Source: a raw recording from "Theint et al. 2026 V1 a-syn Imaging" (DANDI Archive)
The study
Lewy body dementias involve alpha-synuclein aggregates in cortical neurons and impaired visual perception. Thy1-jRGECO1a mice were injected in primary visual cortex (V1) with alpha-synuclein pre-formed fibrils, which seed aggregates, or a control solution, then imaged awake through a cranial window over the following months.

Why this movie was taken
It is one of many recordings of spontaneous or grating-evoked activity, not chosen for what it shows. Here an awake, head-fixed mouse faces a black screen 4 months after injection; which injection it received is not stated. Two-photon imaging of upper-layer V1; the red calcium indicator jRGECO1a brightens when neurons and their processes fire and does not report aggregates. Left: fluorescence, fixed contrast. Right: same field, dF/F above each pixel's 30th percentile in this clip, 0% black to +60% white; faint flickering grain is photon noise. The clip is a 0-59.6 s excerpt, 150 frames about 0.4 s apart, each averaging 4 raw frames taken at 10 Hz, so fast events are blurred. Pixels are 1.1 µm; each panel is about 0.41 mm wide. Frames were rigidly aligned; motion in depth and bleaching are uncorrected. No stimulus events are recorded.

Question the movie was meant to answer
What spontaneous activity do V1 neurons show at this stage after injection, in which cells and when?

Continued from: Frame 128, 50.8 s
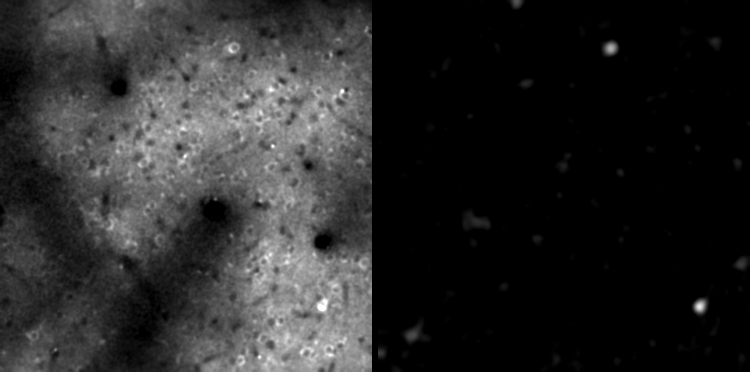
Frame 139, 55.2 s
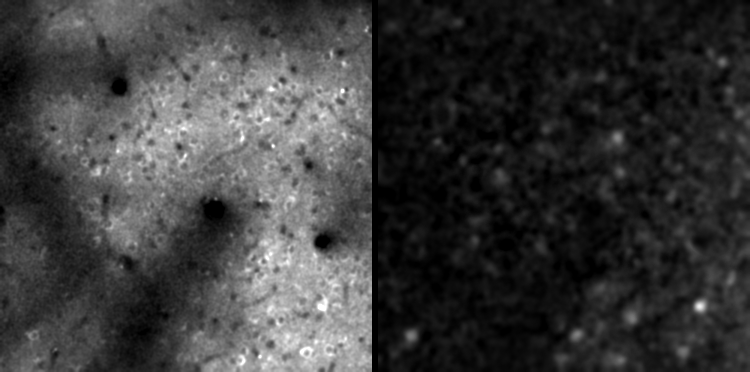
The network runs through two more lulls, with single neurons bursting between them, before neuropil lifts again. The upper-middle ring cell is gone by 51.6 s, while the lower-right soma is only faint, as expected for calcium being pumped out after their bursts. At 52.4 s a ring cell above and right of the central vessel flares, in raw fluorescence too, and leaves a faint remnant at 52.8 s while the surrounding felt is dark, so a real brief burst is likely.

Firing then moves to a left-hand soma, raised at 53.6 s and brightest at 54.0 s, and to two close neighbours above the right-hand vessel at 54.4 s. One of them is still raised at 54.8 s, and both are gone by 55.2 s, so their shared input remains a guess. At 54.8 s two somata left of centre brighten together, including the upper of the pair that flared at 38.0 s.

At 55.2 s neuropil stays raised, now most at lower right. The lower-right soma flares again, and the lower-left ring cell has been back since 54.8 s, so both probably fire repeatedly. Nearby vessels and inactive cells keep their profiles as the lower-right soma brightens, which favours firing over a return to an earlier depth.

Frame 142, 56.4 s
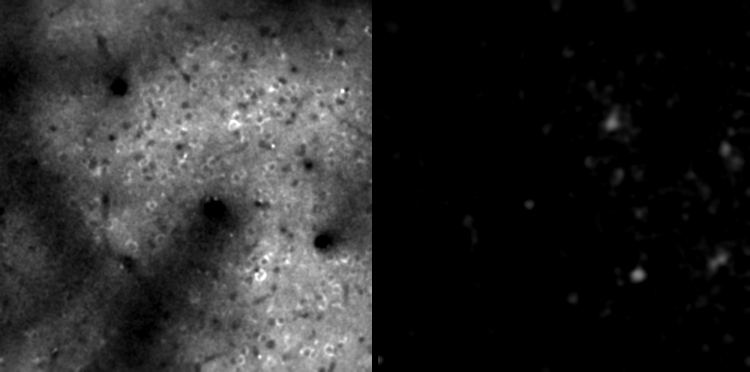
The network hands its firing from the lower field to neurons on the right and below the central vessel, then the neuropil collapses again. At 55.6 s several somata are active together: one at the right edge flares most strongly, joined by a cluster above and right of the central vessel. Cell profiles are steady then, so shared input is plausible. The right-edge soma is weaker at 56.0 s and faint by 56.4 s, as expected for a burst followed by calcium clearance. Its close neighbour rises as it dims, so shared local input is possible but unproven.

A ring cell below and right of the central vessel flares at 56.0 s and stays bright around a dark nucleus at 56.4 s, in raw fluorescence too; it is the same cell that fired at 6.4–7.2 s. Another, above and right of that vessel, brightens as the surrounding felt goes dark, which favours firing, though it is seen only once.

The lower-right soma weakens at 55.6 s and is nearly gone at 56.0 s, an orderly decay while its surroundings keep their profiles, which supports a real burst at 55.2 s. The field-wide drop of about 7% at 56.4 s also comes without a change in profiles, so it probably reflects ending input more than motion.

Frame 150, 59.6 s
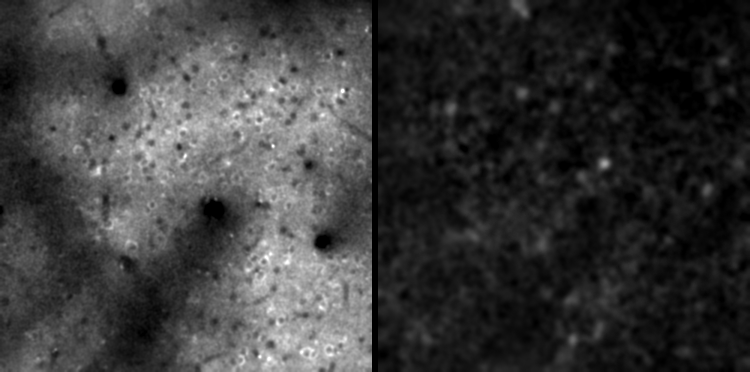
The network ends as it has run throughout, with sparse firing passing between separate neurons while the neuropil swings around them. At 56.8 s almost everything is below baseline, yet the ring cell below and right of the central vessel and the one above it leave faint remnants. This supports bursts followed by calcium clearance, including in the upper cell I had seen only once.

Neuropil rebounds sharply at 57.2 s with several somata, though the tissue also shifts then. By 57.6 s two left-hand somata stand out, and the lower one is still weakly visible at 58.0 s. A lower group, at the left, middle and right corner, is raised by 58.0 s and stronger at 58.4 s, with a trace left at lower left by 59.2 s. Shared input could link them, but one coincidence is weak evidence.

The field falls about 10% at 58.8 s and stays dark at 59.2 s. One soma above and right of the central vessel is raised even then and strengthens at 59.6 s, so it probably keeps firing. Neuropil recovers at 59.6 s, clearly in the left half and lower field but hardly at upper right. A rise within 0.4 s is not too fast for synaptic input, but some tissue movement may add to it.

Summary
Excitatory neurons in upper-layer V1 fire when synaptic input drives them to threshold. Spikes admit calcium, jRGECO1a brightens, and pumps then clear the calcium: isolated somata here fell to about half in 0.4 s and a quarter in 0.8 s. Over this minute the network stayed sparse, with small, changing sets of somata active. The best-supported bursts were a ring cell right of the central vessel's shadow (33.6–34.8 s), two neurons left of the central vessel (38.0–39.2 s), an upper-middle ring cell (50.4–50.8 s) and a ring cell below and right of the central vessel (6.4–7.2 and 56.0–56.8 s). Two separate left somata, about 40 µm apart, recurred: the lower at 20.0, 26.4–27.6, 40.0–41.6 and 46.0 s, the upper at 18.0, 26.4–28.0, 42.4–44.4 and 45.6–46.4 s.

Neuropil swung by about 10% either way, high at 2.8, 10.4, 34.0 and 40.0 s and low at 0.8, 23.6, 47.6, 49.6 and 58.8 s. Static bright profiles barely followed these swings, and the sharp falls came without unusual change in cell profiles. The falls are fast, but in other Thy1-jRGECO1a mice the signal halves in 0.11–0.18 s (PMC6181368). Calcium in dendrites and axons therefore probably explains most of them. Real tissue shifts did occur, around 7.2–8.8, 10.0, 18.4–20.8 and especially 40.0–42.4 s, and often accompanied rises.

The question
The movie answers this largely. It shows sparse spontaneous activity, with individual neurons brightening for about 0.4–2 s and some recurring, set on field-wide neuropil swings. Somata were not fully independent: the number bright together varied about twice as much as when their timings were shuffled, also outside the main tissue shifts, and rose with neuropil. Two other black-screen recordings, one from this mouse and one from another, gave the same pattern. Group activity at 10.4, 20.0 and 40.0 s is the least secure, because the tissue moved then. Exact firing rates, spike counts and true silence cannot be read from these frames. In other work, fibrils injected into striatum raised spontaneous activity and synchrony in somatosensory cortex (PMC8643497), but with no stated injection or aggregate marker nothing here can be attributed to alpha-synuclein.

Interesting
1. Somata were active while neuropil was dark (42.8, 45.6, 50.8 s), although on average they followed it. Local firing may persist when shared input is weak. Confidence: moderate for the bursts, low to moderate for the decoupling. Test: multi-plane imaging with a calcium-independent structural marker, plus pupil and running records.

2. Some neurons were active repeatedly, including both left somata and a lower-right soma (26.4, 50.4–51.2, 55.2 s), and two cells about 40 µm apart flared together at 38.0 s. This could mean highly excitable cells and shared local input. Confidence: moderate for recurrence (lower for the 20.0 and 40.0 s events), low for shared input. Test: faster, longer recordings to compare pair correlations with shuffled data, then targeted patch recordings.

3. A few compact spots in the upper right stayed bright in raw fluorescence (0.0–59.6 s) without matching dF/F flares. They may be indicator trapped in lysosomes, known for jRGECO1a and found in Thy1 lines too (PMC4846379, PMC6181368), or lipofuscin; they are not evidence of aggregates. Confidence: moderate for persistence, low for identity. Test: image autofluorescence in unlabelled mice, then stain for LAMP1 and phosphorylated alpha-synuclein.

